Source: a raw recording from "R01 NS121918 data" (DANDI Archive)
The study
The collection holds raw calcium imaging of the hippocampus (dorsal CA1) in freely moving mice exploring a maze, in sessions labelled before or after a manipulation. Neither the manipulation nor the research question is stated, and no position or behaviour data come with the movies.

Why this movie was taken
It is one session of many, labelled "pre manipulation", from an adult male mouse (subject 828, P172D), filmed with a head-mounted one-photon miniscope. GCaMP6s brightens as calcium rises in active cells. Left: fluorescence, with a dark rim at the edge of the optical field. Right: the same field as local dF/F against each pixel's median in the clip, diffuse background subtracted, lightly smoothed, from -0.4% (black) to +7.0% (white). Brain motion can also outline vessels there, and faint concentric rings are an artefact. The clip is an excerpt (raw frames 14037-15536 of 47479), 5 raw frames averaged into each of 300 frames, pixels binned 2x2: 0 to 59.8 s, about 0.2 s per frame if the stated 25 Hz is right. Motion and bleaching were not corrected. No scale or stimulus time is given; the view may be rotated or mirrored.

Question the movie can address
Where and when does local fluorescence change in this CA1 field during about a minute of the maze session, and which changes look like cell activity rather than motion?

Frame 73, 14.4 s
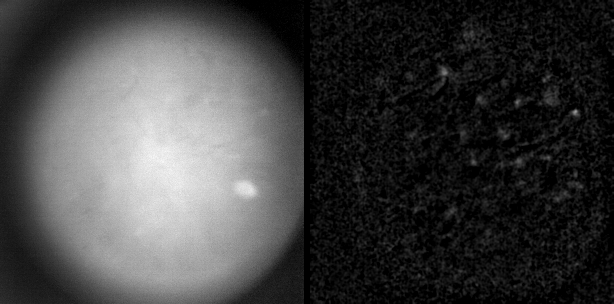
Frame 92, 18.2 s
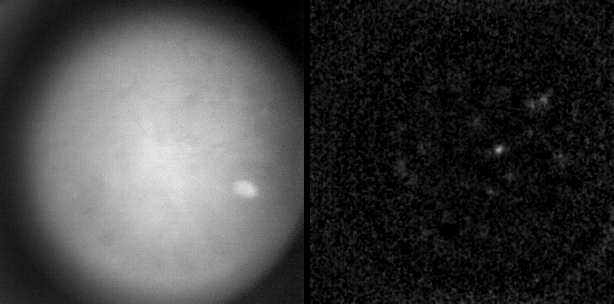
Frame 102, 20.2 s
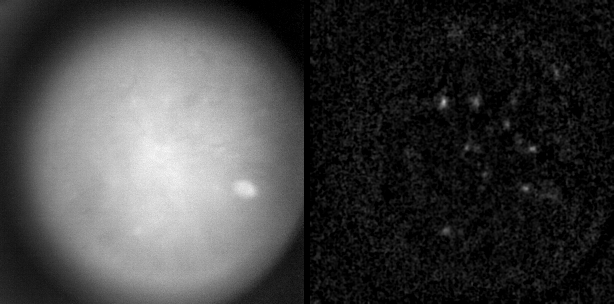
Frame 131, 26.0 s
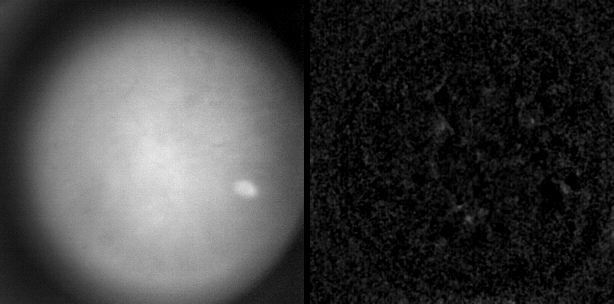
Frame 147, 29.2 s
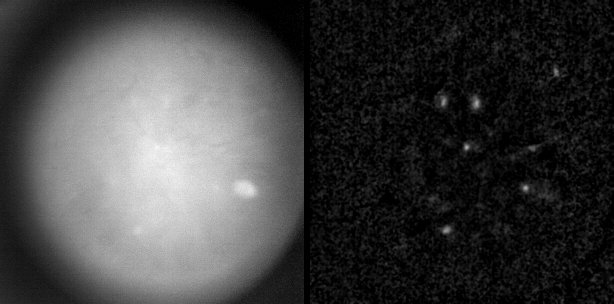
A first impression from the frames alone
Almost the same set of cells is raised at 20.2 s and again at 29.2 s. Seen: about seven compact spots plus one diffuse patch at 20.2 s fall, by eye, within less than a soma width of spots at 29.2 s, though their relative brightness differs. Both frames have few vessel streaks, and the sampled frames between them (22.2 to 29.0 s) do not show the full set. The notes treated these as two unrelated scattered groups. Established: CA1 cells can be reactivated as groups when an animal revisits a place or during population bursts. Inference: this could be one assembly recruited twice. The earlier overlap test asked how many cells were active together, not whether the same cells returned, so it does not exclude this. The main alternative is the tissue returning to one focal depth and revealing the same somata.

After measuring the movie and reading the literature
Same small cell group lights up twice
Six of the seven spots that stood out in one frame of a mouse hippocampus movie lit up together again about nine seconds later (on the stated clock) and together in no other event of the minute, each time just after the same neighbouring spot; ordinary place cells would do this if the mouse passed the same part of the maze twice, but there is no position record to test that.

CA1 pyramidal cells fire when an animal is at particular places, so the same small group should light up whenever it passes the same spot. The needed test, aligning the two moments with the mouse's position and speed, cannot be run: the record holds neither. What follows is about cells, not cause.

The first reader saw that the lit cells at 20.2 s and 29.2 s look alike. They are largely the same. Detecting spots in frame 102 alone gave seven; six are raised again in frame 147, and no event outside 147-148 raises more than two. The reverse test gives six of seven, next best three (both p=2e-4, the floor of the shuffle). Positions agree to about a pixel. Four are clean compact spots brightening by 1.4-3.1%. One matching spot lies on a vessel-like streak, one 20.2 s spot does not return, and the diffuse patch is weak. Whole-frame tests are less decisive, at p 0.02-0.05, and a strict filter keeps only two active cells per frame.

Refocusing, the reader's main worry, fares poorly. The frames differ in focus rank, better-matched frames lack the pattern, and the pair ranks fifth of 42,195 after regressing focus, shift and non-cell similarity. Yet those factors explain 69% of pixel similarity overall, and this pair's non-cell similarity is at the 94th percentile, so a pure depth change is not closed. Shifts and edge slopes are too small to make the spots. Recomputing the signal with another filter keeps them, but averaging five raw frames hides order within 0.2 s.

There is a hint of order. One neighbouring spot leads the set by one to two frames both times and has faded when the set rises; a second leader is strong only the first time. This suits movement through a place slightly better than a burst, but does not decide it.

Recurrence of cell sets also exceeds shuffle in all three other movies opened, though removing motion-linked cells cuts it to 28/198, 12/162 and 5/146 frames (3/66 here). Consistent forward order beats shuffle in three of four movies, narrowly in two of them.

"One assembly recruited twice" is therefore right that the cells return; that they form a unit is untested. Place-tuned revisit is the likeliest cause, about 70%. The nearest paper opened, PMC8017225, plots recurring CA1 ensembles across trials on a track. Nothing of principle is new: a real observation with, most likely, an ordinary explanation, from two events in one animal.

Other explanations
1. Population burst recruiting one assembly twice (about 18%). For: four clean spots rise within a single frame both times. Against: one spot leads both times and five of six spots persist at 148. No LFP or speed, so not excluded.

2. Return to one focal depth or position (about 5%). Focus rank 272 vs 157 of 300; frames matched to 147 in focus and shift reach at most 0.32; the pair ranks 5th after regressing non-cell similarity, focus and shift. Shifts at these frames are under 0.3 px, on slopes up to 1.35% per px at the clean spots, so about 0.4% against 1.4-3.1%. Measurements going the other way: those covariates explain 69% of pixel-similarity variance, and non-cell similarity of this pair is itself at the 94th percentile. A pure z change lacks a direct test.

3. Chance overlap (about 3%). Blind test p=2e-4; whole-frame tests only p 0.02-0.05.

4. Repeated or spliced frames (<1%). No adjacent fluorescence frames are identical; the two frames differ in brightness ratios and in one spot.

5. Projection, averaging, excerpting or display (about 1%). No projection is involved. Median baseline and blur subtraction cannot place the same compact spots at two chosen times; I recomputed dF/F from the left panel with a different filter after shift correction and they remain. Averaging 5 raw frames does hide order within 0.2 s and could make a fast sequence look synchronous. The excerpt, about 3% of the session, limits how often this can be said to happen.

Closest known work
Nearest, PMC8017225 (opened): miniscope calcium imaging in CA1 of mice on a linear track; population vector overlap between odd and even trials is diagonal, that is, the same ensemble recurs at the same place; its Figure 6 caption says it plots this. Same: recurring CA1 ensemble, miniscope. Differs: tracked position, many trials. What is left as new here: nothing of principle, only this instance in this recording, found without position.
PMC9314334 (opened): CA1 imaging of mice running back and forth on a 120-cm track; responses of the same neurons fluctuate across passes, like the changed brightness here. Position known.
PMC8775446 (opened): CA1 miniscope, GCaMP6s among other indicators, circular track, about 19 laps in 15 min. Position known.
PMC12517686 (opened): voltage imaging of CA1 ensembles synchronous within about 25 ms, relevant to the burst rival; head-fixed.
PMC6430812 (abstract seen in a check, not opened): recurrence of CA1 place cell sequences.

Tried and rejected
My first draft claimed a five-frame ordered sequence and widespread forward-ordered recurrence in all animals. The flank test does not support that strength, so I narrowed it: two-step order for this pair, and order above shuffle in 3 of 4 movies, narrowly in two. In a check forward runs exceeded reversed, but reversed runs also exceeded the shuffle in all four movies, and in one movie the motion-regressed forward value (0.275) barely passed the shuffle maximum (0.263). The raw recurrence counts of a check were inflated by motion or brightness. phase_cross_correlation failed on a parameter and was replaced. The strict filter leaves two active cells per frame. A lap-length diagonal through this pair is not clear. Event profiles fall to 0.54 and 0.22 one and two frames after peak; from general knowledge this is fast for GCaMP6s on the stated clock, and a check gave no usable GCaMP6s figure, so a longer true gap than 9 s is only a suspicion. Searches for position-free analyses gave nothing closer.

